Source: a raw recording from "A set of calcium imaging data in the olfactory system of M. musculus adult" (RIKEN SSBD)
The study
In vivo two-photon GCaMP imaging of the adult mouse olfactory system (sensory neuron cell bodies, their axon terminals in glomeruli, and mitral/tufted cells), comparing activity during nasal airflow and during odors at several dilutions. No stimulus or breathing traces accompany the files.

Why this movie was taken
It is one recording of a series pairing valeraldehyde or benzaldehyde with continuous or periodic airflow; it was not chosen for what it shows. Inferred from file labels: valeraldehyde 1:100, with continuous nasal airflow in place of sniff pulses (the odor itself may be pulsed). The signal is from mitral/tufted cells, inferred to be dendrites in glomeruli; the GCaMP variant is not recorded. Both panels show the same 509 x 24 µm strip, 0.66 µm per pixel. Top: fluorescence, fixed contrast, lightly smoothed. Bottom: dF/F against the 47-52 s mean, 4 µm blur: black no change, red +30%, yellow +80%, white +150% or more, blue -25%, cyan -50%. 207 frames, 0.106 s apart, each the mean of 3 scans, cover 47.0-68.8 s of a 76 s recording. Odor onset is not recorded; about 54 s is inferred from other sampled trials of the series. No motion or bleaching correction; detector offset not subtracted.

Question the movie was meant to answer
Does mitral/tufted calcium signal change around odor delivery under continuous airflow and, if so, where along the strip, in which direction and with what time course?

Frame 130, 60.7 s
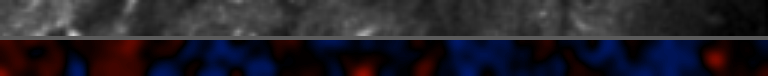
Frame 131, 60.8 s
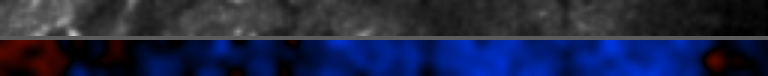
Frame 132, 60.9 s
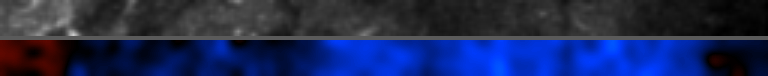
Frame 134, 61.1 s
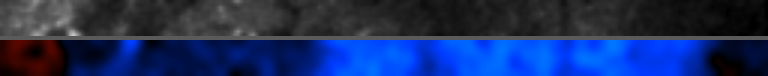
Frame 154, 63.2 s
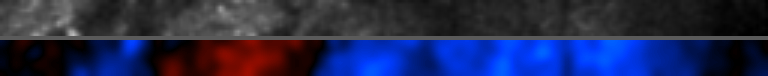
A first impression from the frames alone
After the odor bursts, core calcium falls well below rest and stays low for seconds. Seen: the core passes through its pre-odor level at 60.7 s, reaches about 35% below it at 61.3-62.1 s, and is still about 11% low beyond the gap at 68.8 s. The low has a sharp border with the late stretch, which fell only about 7-10%. Established: GCaMP can fall below baseline only if resting fluorescence is partly calcium-dependent. Inference: at least a third of the core's resting signal may reflect ongoing activity, possibly driven by the steady airflow, which odor then switches off through inhibition, after-hyperpolarization or adapted sensory input. The notes report a similar low in a second trial. The unsubtracted offset would make the true drop larger. Depth drift is not corrected.

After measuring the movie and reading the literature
After odor, smell-relay signal drops below rest
In all six recordings opened, when a strong odor stops, calcium signal in the mouse brain's first smell relay falls well below its resting level for one to several seconds, and part of the strip briefly responds less to the air puffs that normally drive it.

The tests that would settle the cause could not be run: no odor-free blank, no red marker, no trial with the continuous airflow stopped, and no sensory-terminal movie of these glomeruli.

What is seen is firm. When the odor ends, mitral/tufted signal falls through rest at 60.7-60.8 s, is lowest near 61.6-61.8 s and recovers over seconds. In movie 52 the fall is 31-32% in three core regions and 22% in the fourth, with 10% left just beyond the gap at 68-69 s. All four core regions fall below rest in 6 of 6 movies, by at least 16 pre-odor SDs. The low is not confined to the core: the stripe at 75-95 um and the stretch at 115-190 um also dip in 6 of 6, less deeply. All six movies show one strip, presumably one animal.

Display processing did not create it. The gray panel subtracts a black level, which enlarges the percentage, but the color panel shows the fall too. Lateral movement is about a pixel or less. The map of the low repeats between trials and differs between odors. Under continuous airflow, regions with larger odor responses fall further in 4 of 4 trials. Under periodic airflow the rule is weak in 2 of 2, and one region with a small relative response has the deepest low, or close to it. With benzaldehyde a weakly driven stretch stays low longest.

The periodic trials show what happens to airflow-driven pulsing. On rechecking with windows clear of the falling edge, the loss is narrower than I first wrote. Beyond the gap, pulsing at 61.9 s is 5% of its pre-odor size in one trial and 13-14% in the other, and it is also low relative to mean fluorescence. At 215-370 um the loss is brief, and in one trial no greater than at 115-190 um. That stretch keeps 43-48%, so the puffs had not stopped, but a partial fall in flow remains possible. The left edge proved unreliable as a control. A fixed quiet floor is not supported, because benzaldehyde lows end higher beyond the gap.

The reader's inference that resting fluorescence is partly calcium-dependent is the best reading; blood flow, pH and GCaMP nonlinearity are not excluded. That steady airflow drives the resting activity is untested, as is the choice between reduced input, after-hyperpolarization and inhibition.

The nearest paper opened, PMC8059884, links mitral/tufted suppression to reduced glutamate drive, mostly during odor. The seconds-long low after offset, and weaker airflow response beyond the gap, are what is left. The probable source paper could not be read and its Figure 8/S8 may plot it.

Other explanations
Drift, movement, bleaching: small shifts, recovery and odor-dependent maps speak against; axial motion is not measured. About 5%.
Blood-flow absorption or pH: not excluded without an insensitive marker; it could lower fluorescence in the most active glomeruli, as seen. It would not by itself explain lower modulation relative to the mean at 380-470 um. About 10% as main cause.
Airflow disturbed at odor-off: modulation continues at 115-190 um (0.43-0.48 at 61.9 s) in 2 of 2 periodic trials, against a full stop, but it is halved there too, so a partial reduction in flow is possible. Not testable in continuous trials. About 10%.
Passive GCaMP decay or odor tail: cannot go below rest (established).
GCaMP nonlinearity: could exaggerate loss of modulation at low calcium; not excluded.
Sensory adaptation/depression versus after-hyperpolarization or inhibition: open.

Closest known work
Nearest opened: PMC8059884 (passages). Same: mouse mitral/tufted glomerular suppression, nearly always with reduced glutamate drive, possibly from adapted sensory input. Differs: scored from odor onset to 0.5 s after offset. Left as new, if not in the unread source: the seconds-long low after offset, and weaker airflow modulation beyond the gap during it.
PMC8474650 (passages): mitral/tufted glomeruli adapt to repeated odor more than sensory input. Differs: reduced odor response, no below-rest airflow measure in passages read.
PMC13116878 (passages): resting glomerular activity partly airflow-driven; no post-odor low in passages read.
PMC6597857 (passages): GCaMP6f suppression depends on baseline activity; inhalation-locked, not post-odor.
PMC7378796 (passages): sniff-locked GCaMP in bulb neurons.
PMC3578271 (passages): OFF and inhibited juxtaglomerular cells.
PMC5719977: one irrelevant passage returned, so not assessed. PMC4585128 (no match; abstract): habituation attributed to reduced peripheral input. PMC8275716, PMC11908152, PMC7335155 (passages): nothing on a post-odor low in passages read.
PMC4463813, PMC8982644: abstract openings only, slice after-hyperpolarization.

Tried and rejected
Changed after rechecking. (1) Dropped: airflow modulation nearly lost across 215-470 um. That used 61.5 s windows overlapping the falling edge; with later windows the clear loss is only at 380-470 um. (2) Dropped: the left edge as proof that puffs continued. Its 0.6 s phase differs by about 170 degrees before and after odor in both periodic trials, so it is not a reliable airflow marker and may be motion or mixed signal. Only 115-190 um remains, itself reduced by half.
(3) Dropped: fixed quiet floor. Continuous and periodic valeraldehyde floors agree to about 0.01 in the four core regions, but benzaldehyde floors are higher beyond the gap (0.117-0.119 vs 0.092-0.096 at 380-420; 0.053-0.055 vs 0.037-0.041 at 420-470).
(4) Fluctuation test: absolute shared fluctuations shrink, relative ones often do not; movie 48 at 380-420 um shows no relative fall. Not support.
(5) Column rho in periodic trials -0.18 and -0.23; left edge rises during the low in movie 52 (+9%).
(6) Loss of modulation begins during odor in 290-370 um (0.15 and 0.33 at 56.5 s), so it is not purely post-odor there.
Drift, duplicates and saturation: none large enough.
Processing: frames average 3 scans and are smoothed; 0.106 s sampling resolves 0.6 s pulses but not spikes. The gray panel is gamma-coded with black subtracted, so its percentages exceed the raw ones; the below-rest fall is present in the color panel too. The baseline is 47-52 s in every movie. Only 47-68.8 s was supplied, so full recovery is not seen at 290-370 um in 4 of 6 movies.

